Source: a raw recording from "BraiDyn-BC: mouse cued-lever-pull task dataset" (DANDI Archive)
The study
25 water-restricted, head-fixed mice learned over 15 sessions to pull a lever with the right forelimb after a tone for water, while the dorsal cortex was imaged. The collection was made to relate cortex-wide activity to movement and to behavioural change during learning; mice were also imaged at rest and during sensory stimulation under anaesthesia.

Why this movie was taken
It is one of many resting-state recordings, from female VG1-GC#99 (VGluT1-Cre::Ai162, 135 days old), awake and satiated after the day 7 task. No tones or rewards; the lever is free. GCaMP6s in excitatory neurons reports population calcium through the intact skull, not single cells. Left panel: blue-excited fluorescence, fixed contrast. Right: blue minus violet dF/F against each pixel's 25th percentile in this clip, -9.9% (black) to +32.5% (white); brighter is more active, and some blood-flow signal may remain on vessels. Olfactory bulbs at top, visual cortex at bottom, left hemisphere on the left. The clip covers 0 to 59.4 s, late in a longer recording; each of 199 frames averages 9 raw frames (about 0.3 s), so faster events are blurred. Scale not recorded. Lever pulls: 0.9, 20.6-21.4, 39.1, 42.3 s; no licks detected. Load-sensor movement is highest at 0-2, 20-22 and 36-40 s.

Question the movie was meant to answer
How does activity across the dorsal cortex vary in space and time at rest, and does it relate to spontaneous movements and lever pulls?

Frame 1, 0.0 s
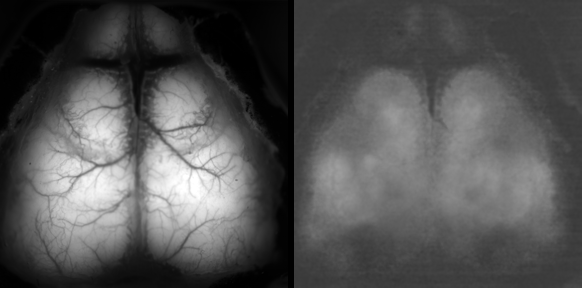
The mouse's dorsal cortex is awake and already moderately active, with both hemispheres engaged in a similar pattern. Excitatory neurons in these areas, from frontal motor cortex through somatosensory to visual cortex, carry GCaMP6s, which brightens when spiking lets calcium in. Each pixel pools many cell bodies, dendrites and axons, weighted toward superficial layers, and the indicator's slow decay outlasts the spikes. In other work, callosal axons and shared thalamic and neuromodulatory input make left and right areas rise together, and spontaneous movement recruits much of the cortex. With no tone or reward and a sated animal, the recording asks how much of this activity arises internally and how much follows movement.

In this frame most of the cortex sits above its own low-activity reference. Calcium is highest in paired frontal patches, probably forelimb-related motor cortex, and in lateral bands that probably include barrel or neighbouring somatosensory cortex. Posterior cortex, in presumptive visual territory, and the olfactory bulbs stay nearer baseline. The load sensor reports strong movement from 0 to 2 s, so a body-movement contribution to this sensorimotor pattern is plausible, but one frame cannot show whether the activity is rising or falling, or which came first.

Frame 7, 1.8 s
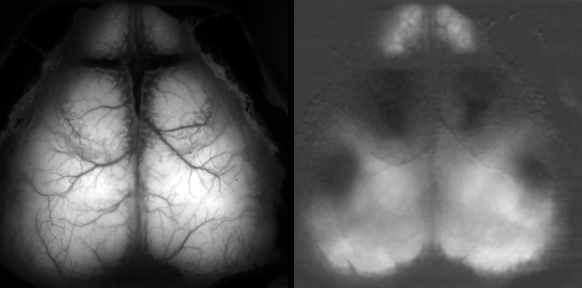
A bilateral wave of excitatory activity sweeps the cortex and then reorganises from front to back, so the first frame caught its rise. By 0.3 s nearly the whole dorsal cortex brightens, frontal motor areas strongly. By 0.6 s GCaMP6s is highest in medial parietal cortex, probably limb and trunk somatosensory and neighbouring association areas, and by 1.8 s the posterior visual margin is among the most active.

The broad rise precedes the 0.9 s pull but falls within ongoing body movement, so movement, arousal or preparation could drive it. The parietal response is broader on the right, not the simple left-sided bias expected from right-forelimb use.

The olfactory bulbs brighten by 0.6 s and stay high, perhaps because sniffing engages mitral and tufted cells; in other awake mice their population calcium follows sniffing even without odour (PMC3610170). Frontal and presumptive barrel patches meanwhile fall to or just below reference. The uncorrected fluorescence falls there too, so spiking has probably dropped and the blood correction alone does not create the dip.

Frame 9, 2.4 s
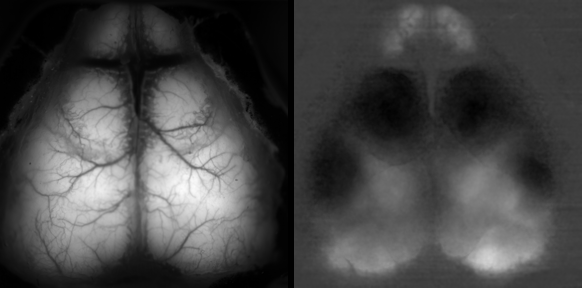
Excitatory activity is now subsiding across most of the cortex, as the stretch of strong movement ends near 2 s. Parietal calcium falls on both sides within 0.6 s, a pace compatible with GCaMP6s clearing calcium after spiking drops, and the olfactory bulbs also lose about half their rise. Presumptive visual cortex fades last: a focus at its posterior edge on the right strengthens at 2.1 s and is still the most active cortical site at 2.4 s, while its left counterpart weakens. Visual input, internal state or delayed recruitment could each explain it.

The paired frontal and lateral somatosensory areas sink further below reference and their dips widen almost symmetrically. These areas were active early in the wave, so post-activation inhibition or loss of shared excitatory drive is plausible. The uncorrected fluorescence falls too, but only about half as far since 1.8 s, so the blood correction deepens the dips and their depth cannot be read as neuronal silence.

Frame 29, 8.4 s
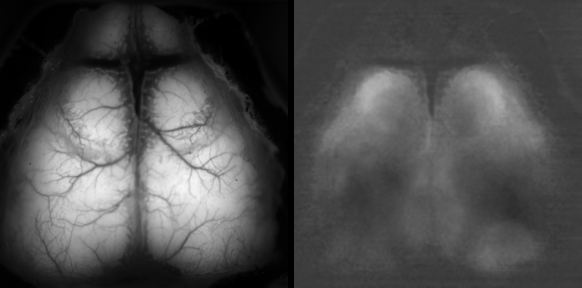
The cortex moves from the end of the movement-associated wave into smaller, mostly bilateral fluctuations that alternate between front and back. The frontal and lateral dips first deepen and merge by 3.3 s, while right presumptive visual cortex stays active. Anterolateral frontal cortex then rebounds at 3.6 s, by about 18 percentage points within 0.3 s on both sides, and probable barrel areas are back above reference by 4.5 s. The uncorrected fluorescence jumps almost as far, so renewed excitatory firing is much likelier than clearing blood.

Frontal activity then fades, and by 6.3 s calcium favours posterior visual cortex and parietal cortex, with a stronger left parietal focus. Anterolateral frontal cortex rises again at 7.5 s, and the medial strip, probably retrosplenial, brightens with it. At 7.8-8.1 s compact medial frontal and lateral patches, possibly whisker motor and barrel cortex, pair while parietal cortex falls, and by 8.4 s activity spreads along the anterolateral edge.

No lever pull occurs here. Load-sensor movement is slightly above its session average at 4-6 s and below it afterwards, so small body movements may contribute early and internal dynamics later; whisking or other facial movements could also drive them. The olfactory bulbs dim, recover by 5.1-6.6 s, then fade as anterolateral frontal cortex rises, so they do not simply follow frontal drive.

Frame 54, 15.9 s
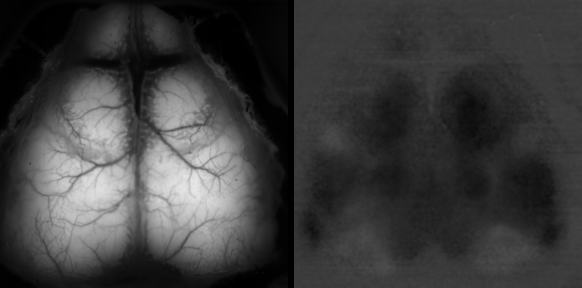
The resting cortex keeps swinging between anterolateral and posterior activity, then falls into a widespread trough, all without a lever pull. By 9.6 s, excitatory activity extends from anterolateral frontal cortex into parietal and somatosensory cortex, filling the earlier parietal low; by 10.8 s it has faded from medial, retrosplenial and barrel areas but persists along the anterolateral frontal and lateral somatosensory rim.

At 12.0 s the balance reverses. Calcium is highest in posterolateral cortex, probably including barrel cortex, with a compact focus on the right, and medial frontal cortex is mildly active while anterolateral frontal areas dip. The olfactory bulbs brighten too, again opposite to anterolateral frontal cortex. Whisking with sniffing could link these sites, but neither is measured here. Frontal cortex rejoins a broad bilateral rise from 12.9 s.

By 14.7 s mainly somatosensory activity remains, slightly stronger on the right, and by 15.9 s most of the cortex lies below reference, deepest in frontal and lateral areas. Presumptive visual cortex is relatively spared. The uncorrected fluorescence falls almost as far, so reduced shared drive or arousal is the likelier cause, with little added by the blood correction.

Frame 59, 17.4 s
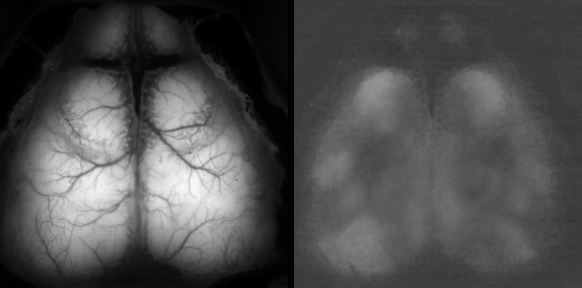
The cortex drops to the bottom of its trough at 16.2 s, then rebounds into a bilateral frontal and lateral somatosensory activation within about a second. By 16.8 s the posterior visual margin, the medial strip (probably retrosplenial and medial motor cortex) and the anterolateral frontal edge are back above reference. By 17.1 s excitatory activity concentrates in paired frontal patches and lateral patches that may represent whiskers or face, while parietal cortex between them stays near reference. By 17.4 s the lateral patches fade, and frontal activity favours the anterolateral edge.

Blood clearance alone usually takes longer and the uncorrected fluorescence rises as much, so shared excitatory drive probably returns, through callosal and thalamic loops or a brief arousal. Whisker or facial movement could explain the frontal-lateral pairing; no licks are detected, and the next pull is three seconds away. Presumptive visual cortex brightens, dims and brightens again within 0.6 s, before and after correction. Slow blood changes cannot flicker this fast, so the cause remains open.

The olfactory bulbs brighten slightly alongside frontal cortex here, so their earlier opposition is not fixed.

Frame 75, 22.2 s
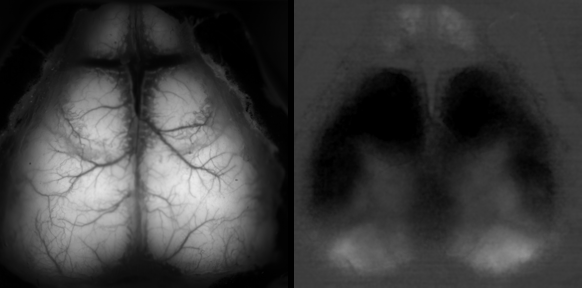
The cortex repeats the front-to-back sequence of the first movement-associated wave, more weakly overall but now with its lead-up visible. Frontal motor activity persists at 18.3 s while presumptive visual cortex fades, then strengthens and spreads into somatosensory and parietal cortex by 18.9 s as posterolateral areas dip. Most of the dorsal cortex is active by 19.8 s, before the 20.6-21.4 s pulls and the rise in measured movement at 20-22 s, so preparation, arousal or smaller unmeasured movements could start it.

By 20.7 s excitatory activity has shifted to parietal and probable limb-trunk somatosensory cortex, again stronger on the right, and the olfactory bulbs are bright. Limb and postural feedback could drive the former, sniffing the latter. The thin midline streak probably reflects the sinus or brain motion.

At 22.2 s the posterior visual margin and, more weakly, the bulbs outlast the rest. The frontal-lateral trough, about 2.4 s after the frontal high, fits reduced firing, but the frontal dip is much shallower in uncorrected fluorescence, so the blood correction exaggerates its depth. This recurrence strengthens the movement association, but not causation.

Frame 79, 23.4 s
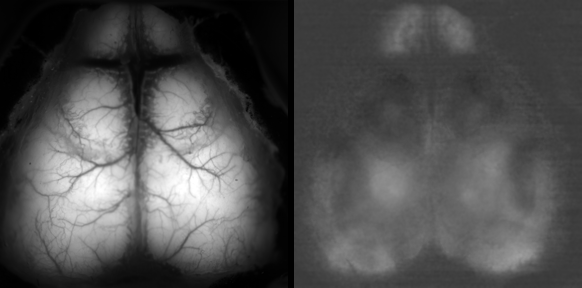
The cortex leaves its post-movement trough through a parietal and visual rebound, unlike the frontal-lateral rebound near 17 s, so recovery has no fixed route. Frontal and lateral somatosensory areas reach their low at 22.5 s, while the posterior visual activity left from the wave fades through 22.8 s. A left parietal focus, probably association or neighbouring trunk somatosensory cortex, emerges first at 22.8 s. By 23.1 s nearly the whole dorsal cortex rises together, a jump within 0.3 s that also appears in uncorrected fluorescence and favours renewed shared excitatory drive.

By 23.4 s left parietal activity is compact and, with right presumptive visual cortex, strongest, while the right parietal response is broader and patchier. This resembles the left-biased focus at 6.3 s, so it may be a recurring resting pattern. Visual cortex brightens again, and the olfactory bulbs recover from near baseline. Frontal cortex only nears reference after correction, but its uncorrected fluorescence is already above it, so part of its lag comes from the blood correction. With no pull here, brief arousal or sniffing is plausible, but neither is measured.

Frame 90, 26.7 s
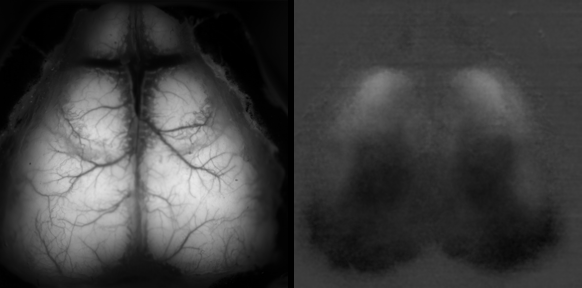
The cortex now runs the opposite way to the first two movement-associated waves, with activity passing from parietal and visual cortex to frontal motor cortex, without a lever pull. Parietal calcium fades by 24.0 s as presumptive visual cortex peaks, more strongly on the right. A left lateral patch, probably whisker or face somatosensory cortex, emerges alone at 24.0-24.3 s. By 24.6 s excitatory activity has jumped to paired frontal patches, and a weaker right lateral patch has joined. The left patch leads and persists through 25.5 s, as unilateral whisker or facial input might produce, though neither is measured. Frontal cortex dims, partly recovers, then concentrates anterolaterally by 26.7 s.

Parietal and visual cortex meanwhile sink into a deep bilateral trough by 26.4-26.7 s, so visual cortex is not consistently spared. The uncorrected fluorescence falls almost as far, and parietal cortex had already dipped at 24.6 s and returned above reference, so one slow blood response does not explain the trough; renewed loss of excitatory drive is plausible. The bulbs fall to baseline or slightly below while frontal cortex activates.

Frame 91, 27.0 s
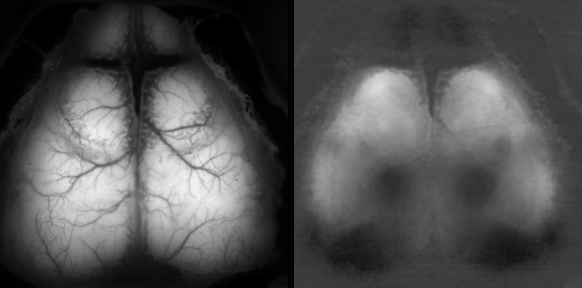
The anterolateral frontal activity that had been building ignites into a large bilateral event, recruiting the rest of frontal motor cortex and lateral somatosensory cortex, probably barrel and face areas, within 0.3 s. GCaMP6s rises far too fast and too widely for blood clearance alone, so synchronous excitatory firing is the likely source, spread through corticocortical and callosal axons or shared thalamic drive. Near-symmetry favours the shared input.

Parietal cortex is lifted around its edges but leaves two compact, matching islands at or just below reference, about 8 percentage points under the cortical average, and presumptive visual cortex stays low at its posterior margin. Both regions led the activation near 23 s, so lingering inhibition or weak recruitment could hold them back. The medial strip returns only slightly above reference.

The olfactory bulbs stay slightly below reference, almost unchanged as frontal cortex surges, so this event neither recruits nor clearly suppresses them. There is no lever pull and body movement is below its session average; whisker or facial movement could contribute but is unmeasured.

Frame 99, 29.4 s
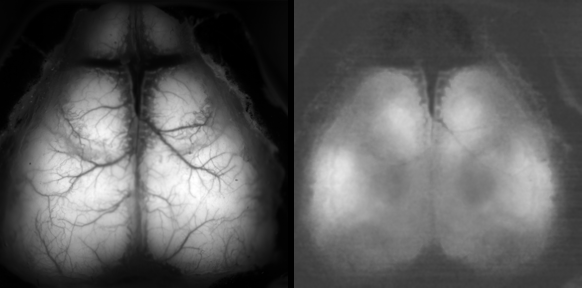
The cortex hands its frontal activity from anterolateral to medial motor areas, pairing medial motor with lateral somatosensory cortex. The anterolateral event has more than halved by 28.2 s, at a pace GCaMP6s decay allows, and nears reference by 28.5 s. Excitatory activity then remains along the medial frontal strip and in posterolateral cortex. Paired medial frontal foci and lateral patches, probably barrel cortex, intensify through 29.4 s. In other mice, barrel cortex strongly innervates whisker motor cortex and its stimulation drives whisking through it (PMC5196025), so whisking or that loop running internally could explain the pairing. The lateral bias moves from right at 27.3-27.9 s to left at 29.4 s.

Presumptive visual cortex stays below reference through 28.8 s, then rises about 7 points within 0.3 s in corrected and uncorrected fluorescence alike, suggesting renewed shared drive. The parietal islands recover too but remain the weaker partners.

The olfactory bulbs stay slightly below reference while frontal activity moves and grows, weakening the earlier whisking-with-sniffing link. No pull occurs.

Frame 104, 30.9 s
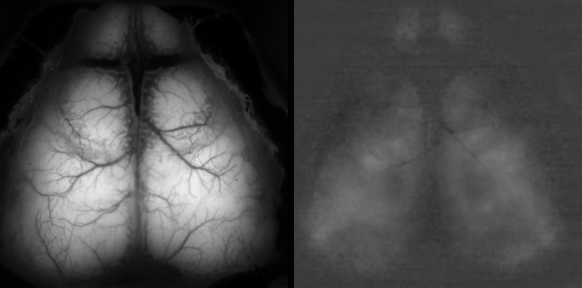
The cortex spreads its paired frontal and lateral activity into a broad bilateral plateau, then loses most of it almost at once. At 29.7 s excitatory activity holds in right lateral somatosensory cortex as the left eases, reducing the left bias, and the parietal islands begin to fill. The medial motor and lateral foci then weaken, and by 30.3 s frontal, parietal and visual cortex are more evenly active, as shared excitatory drive could produce. The corrected signal now averages about 16% above reference across the cortex, matching the first movement-associated wave although body movement is below its session average.

By 30.6 s calcium falls across both hemispheres, with no lever pull. Spiking has probably dropped together. So steep a fall within 0.3 s outpaces usual GCaMP6s decay, yet the uncorrected fluorescence drops just as far, so the blood correction does not create it. At 30.9 s most areas sit just above reference, the left anterolateral frontal edge dips lowest, and small bilateral foci persist in probable limb somatosensory cortex.

The olfactory bulbs recover to about reference by 30.3 s, before the cortex falls, then brighten. Their rise argues against uniform dimming; sniffing is possible but unmeasured.

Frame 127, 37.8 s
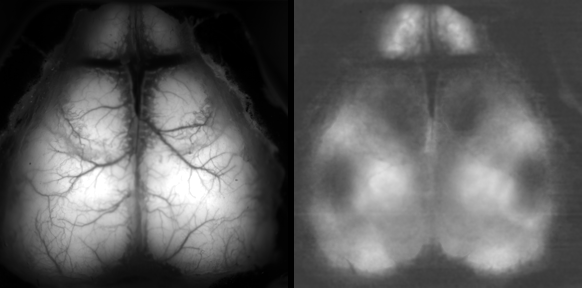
The cortex returns to alternating front and back, then enters its third movement-associated wave, which this time starts posteriorly. Anterolateral frontal cortex rebounds at 31.2 s, frontal and lateral patches pair at 32.1 s, and activity moves to parietal cortex by 33.3 s as anterolateral frontal areas sink. The balance reverses by 34.2 s, with medial frontal and most posterior cortex below reference, so no single uniform blood change explains it.

Frontal and probable barrel patches pair again at 34.8-35.1 s, then anterolateral frontal and lateral somatosensory cortex brighten at 35.4 s. Both fade by 36.0 s, when most of the cortex is near reference. Parietal cortex then leads on both sides at 36.3 s and presumptive visual cortex joins at 36.6 s while frontal cortex stays weak, so this wave does not repeat the earlier front-to-back order. By 37.8 s bilateral parietal calcium is about as high as in the first wave. The rise precedes the next pull (39.1 s) but not the strong movement at 36-40 s, so preparation, postural feedback and arousal remain mixed. Probable barrel cortex falls after a brief 36.9 s high, and with medial frontal cortex becomes a weak island.

The olfactory bulbs climb unevenly from about 34.5 s and reach about 20% by 37.2 s, so they rise through the frontal high as well as the movement; sniffing with arousal is plausible.

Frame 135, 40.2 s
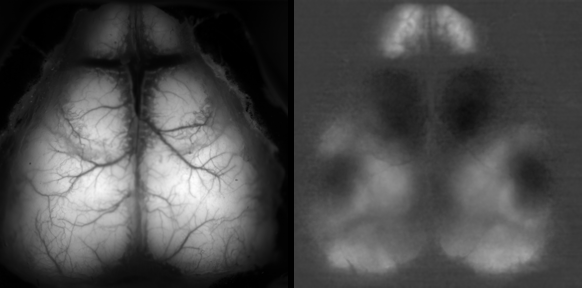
The cortex fires a second surge inside the third movement-associated wave, its strongest activation so far, then shuts down from front to back. Between 37.8 and 38.1 s, lateral frontal and anterolateral somatosensory cortex, probably including face and mouth areas, rise by about 14-17 percentage points and join the still-active parietal cortex on both sides. The cortical average reaches 20%, against 16% in the first wave. This leap outpaces blood clearance, favouring synchronous excitatory input during strong movement; postural or facial feedback is plausible, although no licks are detected.

Medial frontal and probable barrel patches rise too but remain the weakest islands. In other head-fixed mice, superficial neurons of whisker motor cortex hyperpolarise at whisking onset (PMC5196025), so whisking with this movement could suppress them, but it is unmeasured here.

Lateral activity is already falling at 39.0 s, just before the 39.1 s pull, so that pull cannot have triggered the surge. Parietal calcium outlasts it, including a compact right focus beside the barrel patch. By 40.2 s frontal motor cortex lies below reference, most deeply in its medial part, probably through reduced firing, while the posterior visual margin is the most active cortical region. The olfactory bulbs stay high throughout, suggesting a sustained drive, possibly sniffing.

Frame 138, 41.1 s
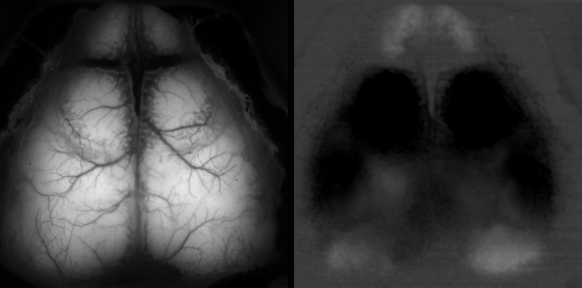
The cortex completes the front-to-back shutdown of its third movement-associated wave and sinks into a trough about as deep and wide as the one at 22.5 s, just after the strong movement ends near 40 s. Frontal motor and probable barrel areas fall first and spread outward, reaching the bottom of the display range by 41.1 s, so their full depth is hidden. The lateral areas recruited at 38.1 s are now among those depressed, about 3 s later, which suits reduced firing. The uncorrected fluorescence dips less than half as far in frontal and probable barrel cortex, so the blood correction exaggerates the depth.

Parietal calcium drains throughout, faster on the right; a compact left focus survives near reference, recalling the left bias after the previous wave. The posterior visual margin again outlasts the other cortical areas, more strongly on the right, but it too is dimming by 41.1 s.

The olfactory bulbs hold up at first, then drop sharply between 40.8 and 41.1 s while remaining above reference. Sniffing or arousal may be subsiding, so their drive outlasts the frontal activity. No cortical build-up is yet visible before the 42.3 s pull.

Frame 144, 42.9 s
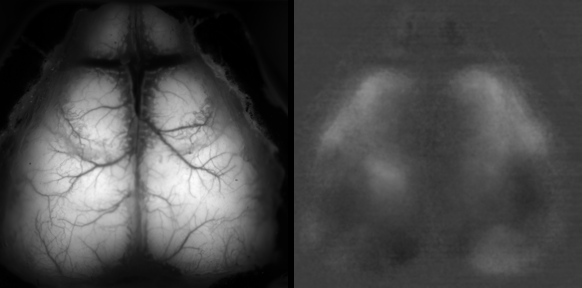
The cortex escapes its trough through a parietal-led rebound, then shifts activity to anterolateral frontal cortex around the 42.3 s pull. At 41.4 s nearly all areas lift together, too fast for blood clearance alone, so shared excitatory drive probably returns. Frontal and probable barrel areas still lag after correction, but their uncorrected fluorescence is already above reference, so part of the lag comes from the blood correction. The left parietal focus leads and holds through 41.7 s, repeating the recovery after the second wave. It precedes this pull, so the pull did not start it.

At 42.0 s parietal and posterior calcium dips while paired anterolateral patches emerge, a plausible preparatory or orofacial signal. They weaken at 42.3 s, then by 42.9 s extend along the lateral edge, possibly with limb or facial feedback, as left parietal activity recovers. No cortex-wide wave accompanies this pull, so the large waves probably track broader movement or arousal.

Left presumptive visual cortex fades before the right. The olfactory bulbs stay slightly raised through 41.7 s before falling to about reference as frontal activity grows.

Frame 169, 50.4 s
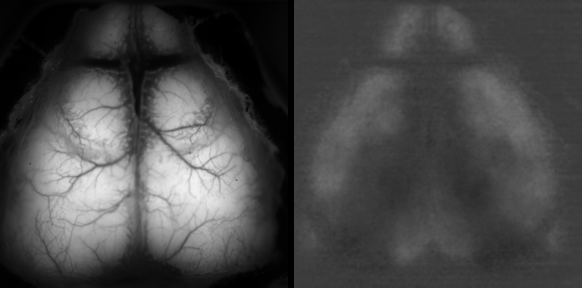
The cortex builds a broad bilateral activation without a pull, narrows it to a probable whisker network, then drops into a frontal trough. From a dip at 43.8 s, excitatory activity jumps at 44.1 s across frontal motor, lateral somatosensory and medial cortex, strengthening by 45.3 s, while paired parietal islands stay low as at 27.0 s. The right island is the darker although the preceding rebound favoured the left, so a blood response to that rebound is not a full explanation; weak recruitment or inhibition is plausible.

The event fades by 46.5 s. Compact medial frontal foci and lateral patches, probably whisker motor and barrel cortex, then recur together from 46.8 s; the barrel patches expand and peak at 49.2 s with neighbouring somatosensory cortex. Anterolateral frontal cortex meanwhile collapses to about 9% below reference on both sides by 49.8 s, nearly as far in uncorrected fluorescence, after only modest activity and near-average movement. A deep frontal trough therefore does not need a large movement-associated wave.

The olfactory bulbs, low at 44.1-45.3 s, brighten to about 8-9% with the barrel peak and stay bright as frontal cortex falls. That revives the whisking-with-sniffing idea, though neither is measured. By 50.4 s barrel calcium has subsided, anterolateral frontal activity has rebounded and the bulbs stay raised, so bulb and frontal activity can coexist.

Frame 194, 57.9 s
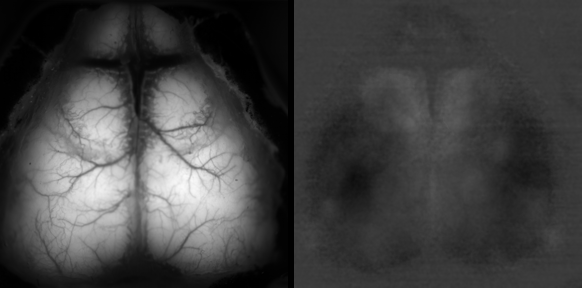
The cortex swings through a series of troughs and rebounds without a lever pull. A widespread fall at 50.7-51.0 s is deepest in frontal cortex, about 10% below reference and about half that before correction. At 51.9 s excitatory activity returns along the midline, probably retrosplenial and medial motor cortex, with lateral patches. By 52.8 s anterolateral frontal and lateral somatosensory areas are low again, more so on the left.

A modest broad rise at 53.7 s leaves anterolateral frontal cortex active at 54.0 s. Frontal cortex dips at 54.6 s while a right parietal focus and presumptive visual cortex stay active, and anterolateral patches return by 55.5-55.8 s. Most of the cortex falls at 56.1 s, and parietal and visual cortex reach their low at 56.7 s as anterolateral frontal cortex recovers. Posterior cortex showed only modest activation beforehand and its uncorrected fluorescence falls too, so withdrawn shared drive or inhibition fits better than a purely local blood response.

By 57.9 s medial frontal activity leads and posterior cortex recovers, resembling 28.5 s, while lateral somatosensory cortex dips, deepest just medial to the probable barrel patch. The olfactory bulbs rise with the 53.7-54.0 s activation, then fall while frontal activity recurs.

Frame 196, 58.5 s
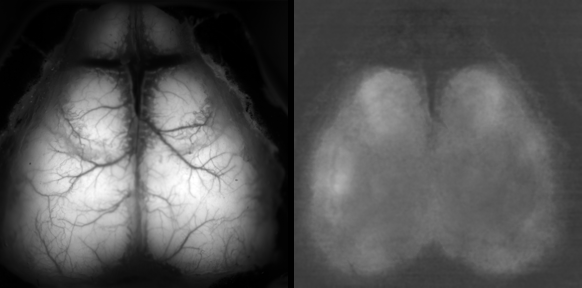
The cortex ignites from medial frontal motor areas into a bilateral activation within 0.6 s, without a lever pull. At 58.2 s excitatory activity jumps in both frontal patches and along the medial strip. Lateral patches, probably barrel or face cortex, join them, more strongly on the left, while parietal islands and the posterior visual margin stay low. By 58.5 s those areas rise above reference too, and calcium is highest in a compact left lateral focus and in anterolateral frontal cortex.

A rise this fast and wide favours synchronous firing through shared thalamic or callosal drive over blood clearance alone. The left bias could reflect unilateral whisker or facial input, which is unmeasured. Here the parietal islands fill within 0.3 s, unlike at 27.0 s, so their exclusion can be brief.

The olfactory bulbs dip slightly, then recover only to about reference, so this event does not recruit them.

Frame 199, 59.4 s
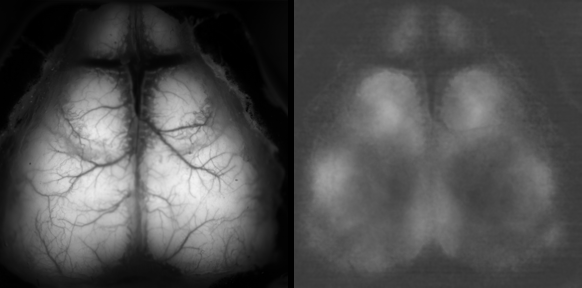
The cortex narrows its broad activation back to a probable whisker network by the end of the clip, after a brief detour through anterolateral frontal cortex. At 58.8 s anterolateral frontal and probable limb somatosensory cortex brighten while medial frontal cortex and the medial strip dim. Left presumptive visual cortex also strengthens for a moment. By 59.1 s the medial strip, probably retrosplenial, recovers while anterolateral frontal activity peaks.

At 59.4 s excitatory activity concentrates in paired medial frontal foci and lateral patches, probably whisker motor and barrel cortex, the left patch still stronger. The parietal islands sink back near reference, the right one first, so their filling was brief; weak recruitment or inhibition is plausible. The olfactory bulbs brighten late, as they did near 49 s. Whisking with sniffing could explain this, but the bulbs stayed low at 29.4 s.

Across the clip, the single strongest activation, near 38 s, accompanies strong movement, yet the quiet plateau at 30.3 s matches the first movement wave in the corrected signal. Parietal and posterior cortex and the bulbs rise with strong movement, whereas medial frontal and probable barrel activity does not follow it. Movement therefore probably adds to ongoing resting dynamics, though unmeasured facial movement remains an alternative.

